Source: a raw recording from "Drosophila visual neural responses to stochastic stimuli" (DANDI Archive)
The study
The authors alter ion channel expression in single cell types of the fly's motion-detection circuit, to ask how the timing of excitatory and inhibitory inputs relates to the speed tuning of direction-selective T4 (light edges) and T5 (dark edges) cells. T4 is excited by Mi1 and Tm3 and inhibited by Mi4 and CT1.

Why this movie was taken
It is one of many recordings across manipulated and control flies, not chosen for what it shows. This living female fly carries RNAi against the calcium channel cacophony in Mi4. Two-photon imaging (930 nm) of the optic lobe records T4 and T5 with GCaMP6f, brighter when calcium rises. Left: fluorescence, fixed contrast. Right: dF/F against each pixel's 25th percentile in this clip, -51.4% (black) to +393.3% (white). It covers 0 to 59.69 s (195 frames, about 0.31 s apart), the first 780 of 12762 raw frames, 4 averaged per frame, assuming 13 Hz. Visual stimuli were used, but what was shown in this clip is not stored. Stripes or uniform flicker are probably stray stimulus light. Frames appear already motion-corrected; black margins and jumps can remain. Smoothed 1 px; scale not recorded; may be rotated or mirrored.

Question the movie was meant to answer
When and where, if at all, does calcium change in T4 and T5 cells of a fly with this Mi4 manipulation during a visual-stimulus session?

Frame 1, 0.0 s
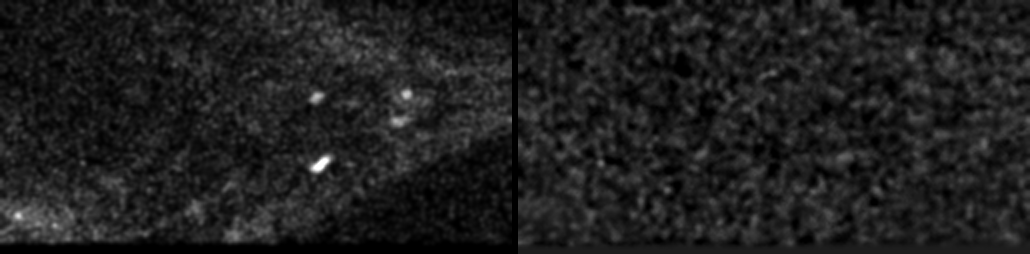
T4 and T5 are the fly's first direction-selective neurons. T4 dendrites read light-edge signals in the medulla, T5 dendrites read dark-edge signals in the lobula, and both send axons to four lobula plate layers, each tuned to one motion direction. In other work, a T4 cell responds when Mi1 and Tm3 excite it before inhibition from Mi4 and CT1 arrives from a neighbouring point in space; motion the opposite way brings the inhibition first and cancels the response. Mi4 is GABAergic, and cacophony is the main presynaptic calcium channel for transmitter release in flies, so its knockdown probably alters the strength or timing of that inhibition. T5 lacks this direct Mi4 input, making it a useful comparison.

At this moment the population looks quiet. GCaMP6f is dim across the neuropil, somewhat stronger along its borders, and dF/F shows only fine, noise-like grain, with no cluster of terminals rising together. A few compact spots are bright in raw fluorescence but not in dF/F, so they sit near their own baseline: perhaps processes with high resting calcium or heavy indicator expression, or autofluorescence. This frame alone cannot separate T4 from T5, or show whether a stimulus is on.

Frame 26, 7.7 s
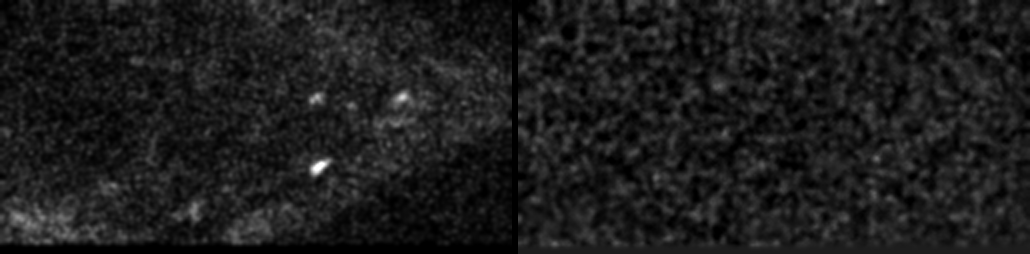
The T4 and T5 population is nearly quiet through these first 7.7 s. The neuropil starts slightly brighter: its signal above the dim tissue is about a fifth higher at 0.3 to 0.6 s than later and settles within about two seconds, with a faint strand near one persistent spot at 0.6 s. This could be cells recovering from whatever came before the clip, but it is weak. After that no group of dendrites or terminals raises its calcium together, and dF/F keeps the same fine grain. A strong response to a moving edge would probably last at least a few hundred milliseconds in GCaMP6f and recruit neighbours. Isolated flecks, such as one near the neuropil edge at 1.2 s, fit noise better than a synaptic response.

The compact bright spots persist with little net change, so they are not brief calcium transients. That leaves steady high calcium, dense indicator or autofluorescence, and the slight reshaping of the pair nearest the edge could be small tissue movement.

If Mi4 inhibition is weakened here, its loss has not produced obvious spontaneous bursts. That would make sense if T4 still needs Mi1 and Tm3 excitation to fire up, but without the stimulus record this silence cannot test the manipulation. A steadily raised baseline would also be invisible in dF/F.

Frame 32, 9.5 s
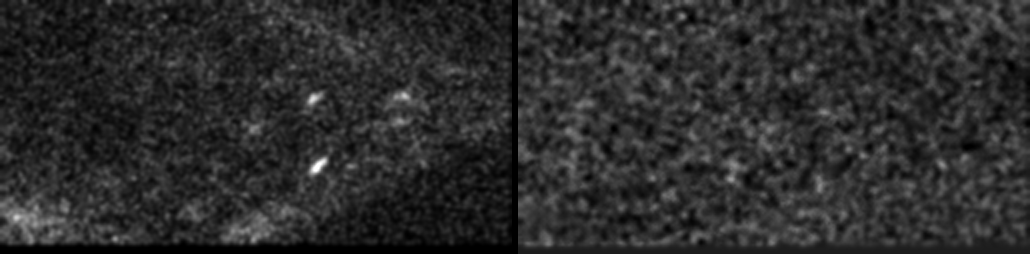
A weak, broad rise in dF/F starts near 8.9 s and covers most of the field by 9.5 s, after a nearly flat stretch from 7.7 to 8.6 s. T4 and T5 could produce this if many cells received excitation together, as with a full-field luminance change. However, the lift is diffuse and includes the dim region beyond the neuropil edge, where few labelled processes should lie, so added stimulus light is at least as likely.

Two local changes are better candidates for calcium entry. A small group of processes inside the neuropil, beside the persistent spots, brightens abruptly at 9.2 s in both raw fluorescence and dF/F and weakens by 9.5 s; at its peak it stands about eight times above its quiet-period fluctuation. The lower border, where it begins to run obliquely toward the persistent spots, also rises a little above its surroundings from 8.9 to 9.5 s. Those local, sub-second courses would fit a few T4 or T5 processes being briefly depolarized as the light starts to change. The persistent spots do not join in. None of these signals yet says anything about Mi4 inhibition.

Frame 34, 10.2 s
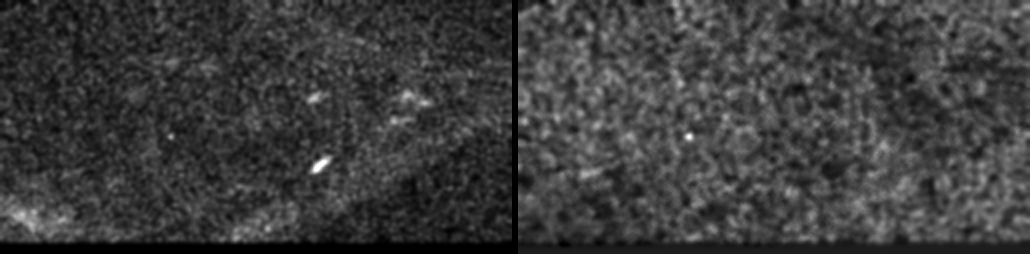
T4 and T5 still show no strong local response, while the broad dF/F rise grows from 9.5 to 10.2 s. It extends into the dim tissue beyond the neuropil edge, yet is weak over the bright lower border and absent from the persistent bright spots. Light added evenly would do this, because it is a large fraction of a dim baseline and a small fraction of a bright one, so stray stimulus light now looks more likely than shared T4/T5 excitation. If so, the fly is probably seeing a luminance change.

A faint local reply may accompany it. The small group of processes that rose at 9.2 s has faded by 9.8 s, as a brief calcium transient would, while the strip of neuropil along the oblique edge stands slightly above the dim tissue beside it at 9.8 to 10.2 s. Both are weak, so they remain candidates. Two pinpoint flecks, one at 9.8 s and one elsewhere at 10.2 s, each last a single frame and recruit no neighbours, so they are probably noise. The spots near the edge change shape again, probably through slight tissue movement. None of this tests Mi4 inhibition.

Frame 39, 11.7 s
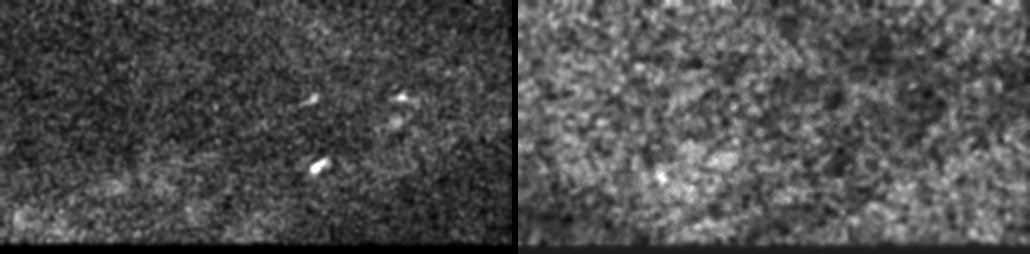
The first regional response in T4 and/or T5 now travels from the lower border into the neuropil. Calcium rises at one end of the lower border at 10.8 to 11.1 s, in both raw fluorescence and dF/F. Small foci just inside it follow at 11.4 s, and by 11.7 s a wider cluster is active still further in while the border has dimmed again. Neighbours taking turns over about a second fit calcium entering successive dendrites or terminals, as they would if an edge crossed their part of visual space; the earlier single-frame flecks did not do this.

The border looks weaker at 11.7 s probably because its own brief response has cleared. The persistent spots keep their places but change shape, so slight tissue movement may add to these changes without easily explaining their order. The broad lift continues beyond the neuropil edge, still favouring stray light, but it would not by itself make these compact patches. T4 and T5 cannot be told apart, so Mi4's role remains untested.

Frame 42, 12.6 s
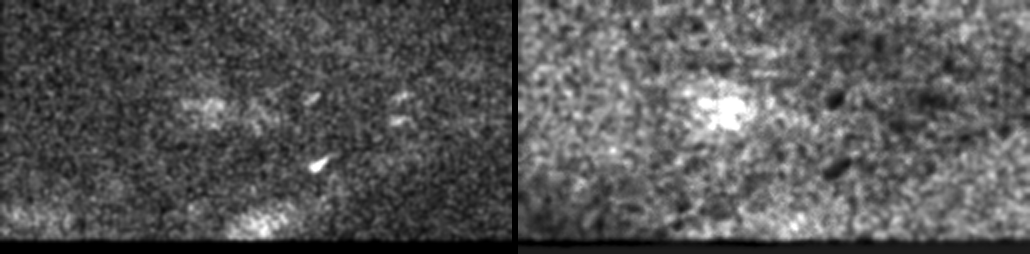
A local group of T4 and/or T5 processes now shows a strong calcium rise, the clearest response so far. The cluster is modest at 12.0 s, strong by 12.3 s, and near the top of the dF/F range at 12.6 s. Its peak also moves deeper into the neuropil as the processes nearer the lower border, active at 11.7 s, fade. Neighbours taking turns this way fit an edge sweeping across the retinotopic map, exciting one set of columns after another.

The persistent spots hold their positions throughout, so tissue movement is unlikely to explain this patch. A second stretch of the lower border, where it runs obliquely beside the dim tissue, brightens at 12.3 to 12.6 s, with a smaller dF/F change over its higher baseline; it may be another layer or neuropil seeing the same stimulus. The surrounding stray light is still rising as both regions respond, so a light edge is a plausible drive. Neither region's identity is known, so these responses show that cells remain excitable in this fly, but not how Mi4 knockdown changed their timing.

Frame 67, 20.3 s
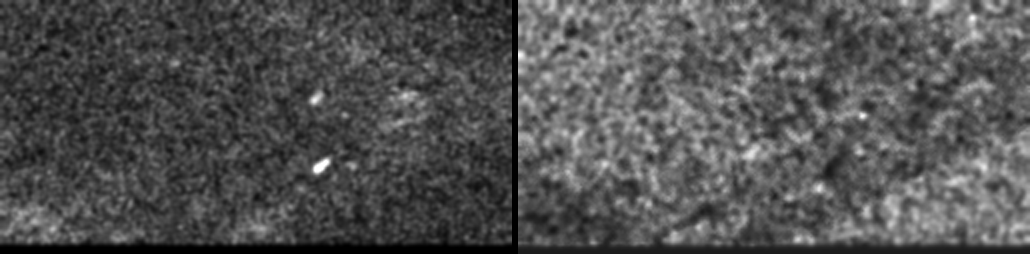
The calcium response in T4 and/or T5 is brief and ends at its deepest sites. The cluster near maximum at 12.6 s is weak by 13.2 s and back at the surrounding level by 13.8 s, and the oblique border, whose activity spread outward along the edge until 12.9 s, fades with it. Two compact foci still deeper in the neuropil begin to rise at 12.9 to 13.2 s, peak at 13.5 s at more than 300% dF/F, and are nearly gone by 14.5 s. They continue the inward sweep from the lower border, as expected if an edge reaches one set of columns after another. The persistent spots hold position, so tissue movement does not easily explain them.

Each site falls within about a second, close to how fast GCaMP6f can report an end to calcium entry, so the drive probably ended as an edge passed. Weakened Mi4 inhibition, if present, has not left these cells firing on.

From 15.1 to 20.3 s no local group responds. The lift beyond the neuropil edge persists, so stray light is probably still present while the cells stay quiet.

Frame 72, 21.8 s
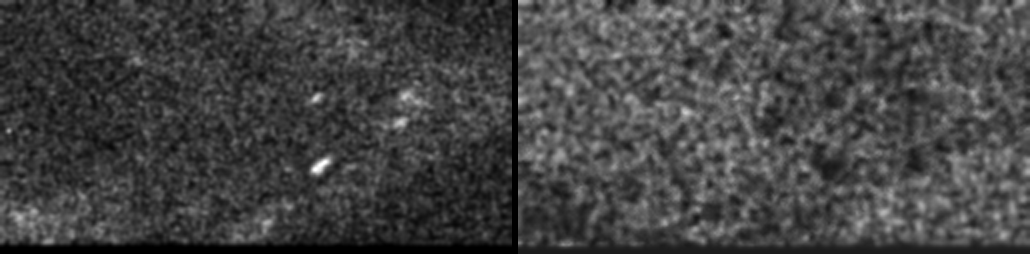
T4 and T5 stay locally quiet while the broad dF/F lift fades, mostly between 21.2 and 21.8 s, both inside the neuropil and in the dim tissue beyond its edge. Calcium clearing from many cells could lower the neuropil signal, but it would not readily explain the same fall where few labelled processes should lie. Less stray stimulus light fits better, and suggests that the display has dimmed or changed.

If the fly did see a dimming, T5's dark-edge pathway could have been engaged, yet no group of processes rises as the light falls. This would be unsurprising for a uniform change, because T5, like T4, responds best to motion. A reply could still follow after this frame or lie outside this plane.

The pair of foci near the neuropil edge sharpens without a matching dF/F rise, so slight tissue movement is likelier than calcium entry. This silence does not test Mi4 inhibition.

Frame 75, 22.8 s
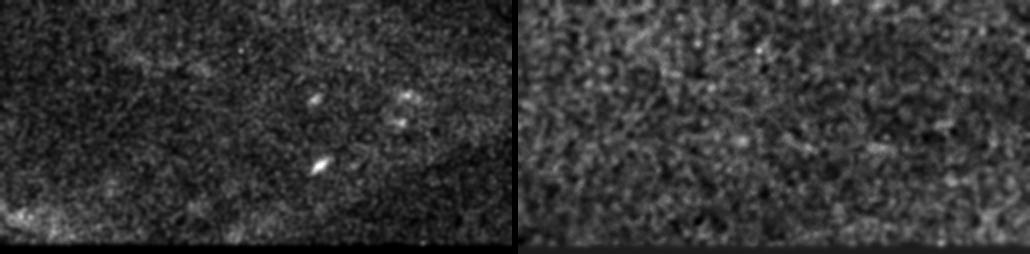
T4 and T5 still give no clear local response as the broad dF/F lift keeps fading through 22.8 s, so the fall I placed mostly before 21.8 s was only part of a longer decline. The dim tissue beyond the neuropil edge darkens too, while the persistent spots stay bright. Losing an even, added light would do this, whereas calcium clearance should mainly affect labelled processes. The gradual fall might mean that the display dims slowly or that a dark region spreads across it, which would be a possible drive for T5, but no group of processes follows it here.

By 22.8 s, a few small foci stand slightly above the grain inside the neuropil, and a faint strand of processes deeper in shows in raw fluorescence. They are scattered and near the noise, so they are only candidates for the start of a weak response. The pinpoint fleck at 22.2 s lasts one frame and is probably noise. Mi4's effect remains untested.

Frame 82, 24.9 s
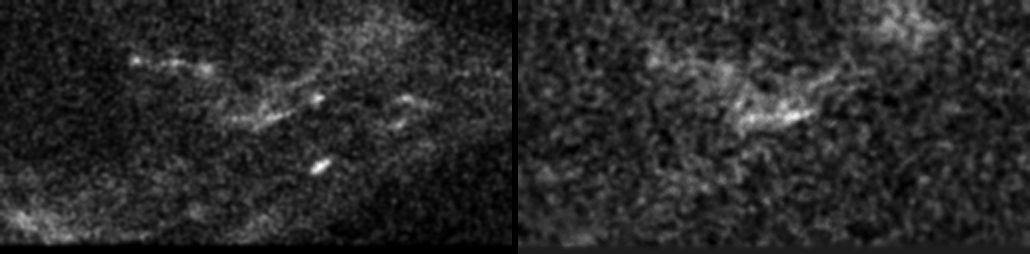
T4 and/or T5 processes now respond in sequence, the strongest evidence yet for an edge crossing the retinotopic map. Calcium rises first at one end of the lower border at 23.1 s and spreads along it by 23.4 s. A patch inside the neuropil is near the top of the dF/F range by 24.0 s and mostly gone by 24.3 s. A thin process deeper in flares at 24.6 s, and by 24.9 s a broader neighbouring strand is active, along with a separate deep patch at the far side. The two foci that ended the first response also peak late, at about 24.9 s, so the inward order resembles the 10.8 to 13.8 s response.

The two responses are not identical. The far deep patch was silent before, whereas the oblique stretch of lower border that fired at 12.6 s stays silent now. Stray light beyond the edge is still falling as the cells respond, and it was rising the first time. Light and dark edges would recruit T4 and T5 differently in this way, although neuropil identity is not established.

The persistent spots hold position, arguing against large movement. Each site's brief activity suggests that its drive ends quickly despite the Mi4 knockdown; without a control, its timing effect remains unknown.

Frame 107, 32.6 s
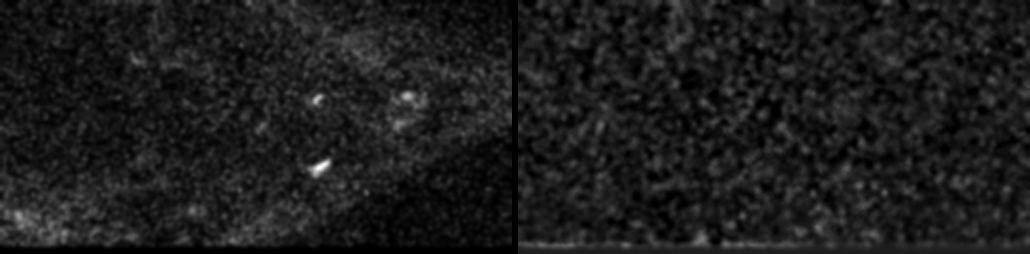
The calcium response in T4 and/or T5 ends quickly, and the population then rests for more than five seconds. The broad strand active at 24.9 s has largely cleared by 26.2 s, leaving a thin line of processes beside one persistent spot and a faint trace of the deep patch; both are close to rest by 27.4 s. Processes nearer the lower border, which fired at 24.0 s, brighten weakly a second time at 25.8 s. The decay fits GCaMP6f clearing calcium after the drive stops, and the late changes may be neighbouring columns or another subtype responding later.

From 27.4 to 32.6 s no group rises, and the broad lift does not return. The persistent spots stay bright throughout, so lost focus is unlikely to explain the silence.

The first response came while stray light was rising and the second while it was falling. A light edge followed by a dark one, engaging T4 and then T5, is therefore more likely than a simple repeat, though the stimulus is not recorded. The cells show no prolonged firing, but without a control this does not reveal what Mi4 knockdown changed.

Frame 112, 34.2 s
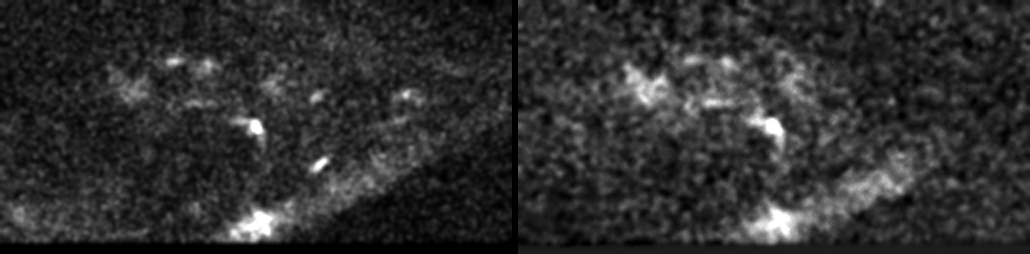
T4 and/or T5 cells respond a third time, and inside the neuropil the order is now deep to shallow. After quiet through 32.9 s, two compact foci deep in the neuropil begin to rise at 33.2 s; they are the pair that came last in the first response. They are strong by 33.5 s, and the patch beside them peaks near 33.8 s. By 34.2 s both are weakening as a hooked process closer to the lower border flares within a single frame. That reverses the inward order of the first two responses, so an edge may be travelling the opposite way across the retinotopic map. The oblique lower border also reverses: its far end rises first at 33.5 s and its near end is strong by 34.2 s, whereas the near end led at 12.3 s. It may be another layer or neuropil seeing the same stimulus.

The persistent spots hold position, so large movement is unlikely. The dim tissue beyond the edge starts to brighten weakly from about 33.5 s, so stray light is returning as the cells respond. Opposite motion should recruit differently tuned cells, but their layers cannot be identified here, and Mi4's effect on timing remains unknown.

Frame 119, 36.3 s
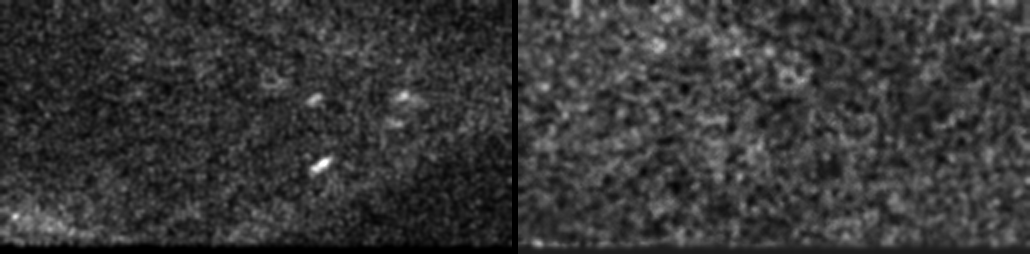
T4 and/or T5 processes finish their third response as a deep-to-shallow sequence. The hooked process and the deeper foci lose most of their calcium between 34.2 and 34.8 s. At 35.1 s a separate cluster flares near the lower border, almost at the top of the dF/F range, and it has nearly faded by 35.7 s. Last, the end of the lower border where the first two responses began brightens weakly at 35.7 s. This completes the reversed order, as an edge reaching one last group of columns might. The persistent spots stay in place, so processes slipping through focus are a weaker explanation.

The oblique border is less tidy: its far end rose first, yet it outlasts the near end, fading only after 34.8 s. A small deep site near one persistent spot also stays raised after its neighbours fall. Different response durations or overlapping layers could explain both better than a single wave.

By 36.3 s the strong responses are over, while the even dF/F lift, including the tissue beyond the edge, has been building since about 33.5 s. The third response therefore occurred as stray light returned. Without a control Mi4's effect stays unknown.

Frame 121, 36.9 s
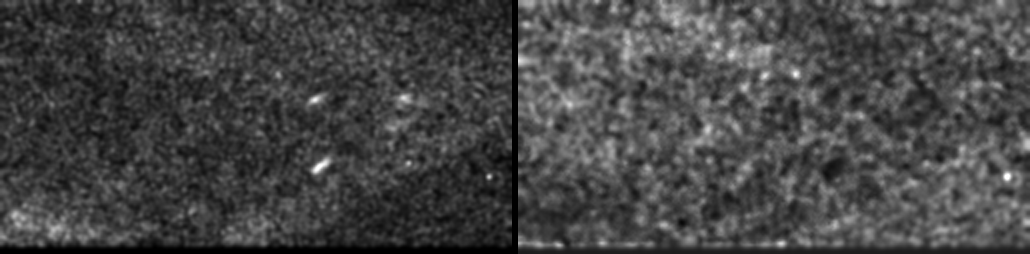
T4 and T5 show only a weak remnant of their third response while the broad dF/F lift strengthens from 36.3 to 36.9 s, clearly including the dim tissue beyond the neuropil edge. The persistent spots show little of it, so stray stimulus light remains likelier than shared calcium entry. The remnant is a faint band of deep neuropil near one persistent spot, which has stayed above its resting level since 34.2 s, so slow calcium clearance or continued drive at this site fits better than a new response. The pinpoint flecks at 36.9 s, one beyond the edge, are probably noise.

The timing is informative. In the first episode much of the light rise came before the first cells responded; here the light only began to rise as the deep cells switched on, and most of its increase came after the response. An edge crossing these cells' receptive fields and the light-leaking part of the display in the opposite order could do this, matching the reversed deep-to-shallow sequence. If so, the third stimulus was probably a light edge moving back, which should engage T4. That remains an inference, and Mi4's effect stays untested.

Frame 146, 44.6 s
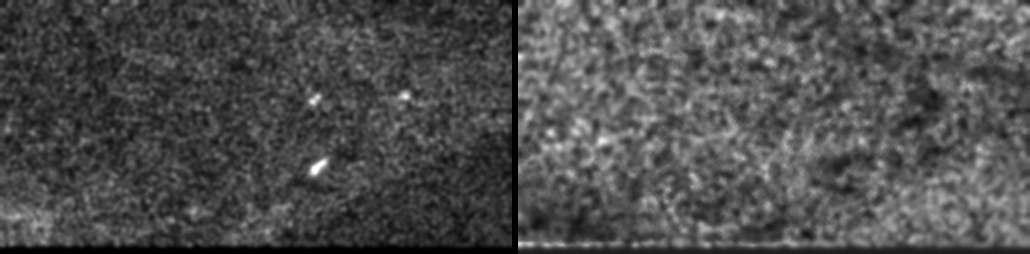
T4 and T5 rest through this interval: no new group of dendrites or terminals rises together, even briefly. The faint deep band seen at 36.6 to 36.9 s stays slightly raised until about 37.8 s and has sunk into the surrounding grain by 38.5 s, so this one site held raised calcium for roughly four seconds after the third response, longer than its neighbours.

The broad lift settles into a plateau. It stays clear in the dim tissue beyond the neuropil edge and weak over the lower border and persistent spots, as expected from steady stray light. It resembles the quiet stretch from 15.1 to 20.3 s, so these cells again seem to ignore sustained brightness, which fits motion detectors waiting for a moving edge. The spots hold position, so lost focus is unlikely to explain the silence, though the pair near the edge still changes shape slightly.

Any weakening of Mi4 inhibition has not produced visible bursts under this light, but a steadily raised baseline would be invisible and no control is available.

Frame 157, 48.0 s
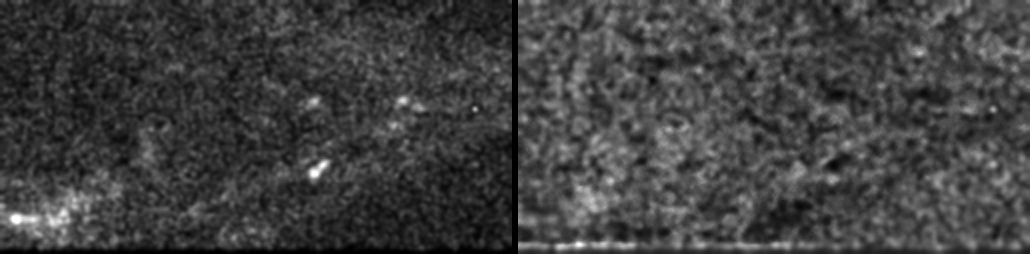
T4 and/or T5 cells respond a fourth time, again from deep to shallow. A faint deep site rises at 45.5 s, and a compact deep cluster switches on between 45.8 and 46.2 s, together with the far deep patch that joined the second response. The cluster is still active at 46.8 s, processes closer to the lower border take over at 47.1 to 47.4 s, and the border responds most strongly at 47.7 s, ending in a bright focus at its outer end at 48.0 s, when the deeper sites have nearly cleared. This is the order of the third response, and fits an edge driving successive columns.

The stray light begins to fade at about 46 s, as the deep cells switch on, and keeps falling through 48.0 s. A dark edge following the same path would do this and would favour T5, which responds to brightness decrements in other work (PMC5582866). The oblique border stays silent, as in the second response, although it fired in the first and third when light was rising. A small tissue shift peaks at 47.4 s, shown by paired bright and dark rims beside the persistent spots; it could distort the later steps but not the earlier onset. Each site's drive still ends quickly; Mi4's contribution remains unknown.

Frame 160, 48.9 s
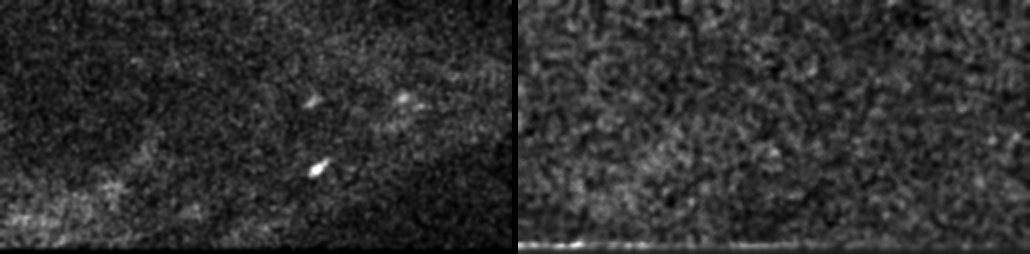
The fourth T4 and/or T5 response is ending as the population returns to rest. The patch along the lower border loses most of its calcium between 48.0 and 48.3 s. A small cluster at the inner end of that band brightens modestly in dF/F at 48.3 s, stays visible at 48.6 s and is nearly gone by 48.9 s. These are the processes that fired strongly at 47.1 s, so this is a second, weaker rise at the same site rather than a later column. It appears as the tissue settles back from its small shift, so part of the intervening dip may be displacement; overlapping subtypes with different delays are another possibility. It therefore does not argue against the deep-to-shallow order.

The bright focus at the border's outer end fades more slowly, with little dF/F, so its baseline is high. The broad lift meanwhile sinks further, inside the neuropil and beyond its edge, consistent with fading stray light. Drive again stops promptly at most sites, but Mi4's role stays unknown.

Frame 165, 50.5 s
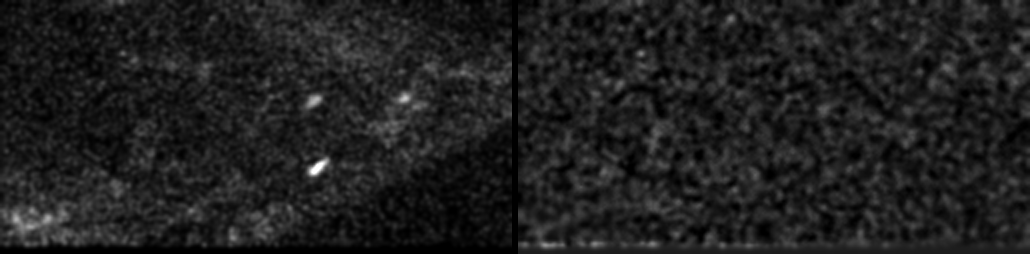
T4 and T5 are returning to rest as the broad lift finishes fading. By 50.2 s dF/F is down to fine grain both inside the neuropil and in the dim tissue beyond its edge, while the persistent spots stay bright, as expected if stray light is withdrawn rather than calcium pumped out of labelled cells.

A weak aftermath of the fourth response lingers near the lower border: a patch there stands slightly above its surroundings through 49.5 s, and a compact focus at its inner end is faintly visible at 49.8 s in raw fluorescence too. Both are gone by 50.2 s. They lie where the response passed earlier, so slow clearance of calcium is as likely as late columns.

Both lifts lasted about 16 to 17 s from first rise to last fade, and each ended over nearly four seconds. A display that brightens and darkens part by part, as under a slowly moving edge, would do this better than a sudden switch, and supports, without proving, the alternating light- and dark-edge idea. The cells show no burst once the light has gone, but Mi4's effect remains untested.

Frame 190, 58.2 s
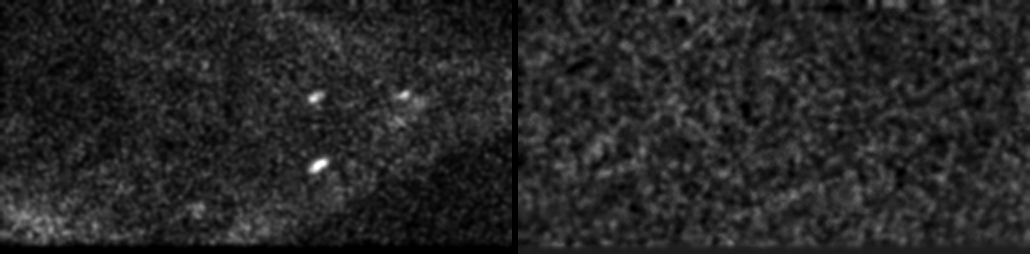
T4 and T5 rest through this interval, with no clear group of processes rising even briefly. A faint patch deep in the neuropil at 50.5 s, weak in both raw fluorescence and dF/F, is gone by 51.7 s. It may be one last late response, but it is close to the noise.

From about 57.5 s a broad dF/F lift begins to return, reaching the tissue beyond the neuropil edge but sparing the persistent spots, so stray light is likelier than shared calcium entry. No local response accompanies it yet, so the light leads the cells, as in the first episode.

The dark gap is about 8 s, much like the previous one, and this onset comes about 49 s after the first. That would fit light and dark edges swept one way, then both swept back, before the cycle restarts. If so, another inward response should follow near 60 s, about when the clip ends. Mi4's effect remains untested.

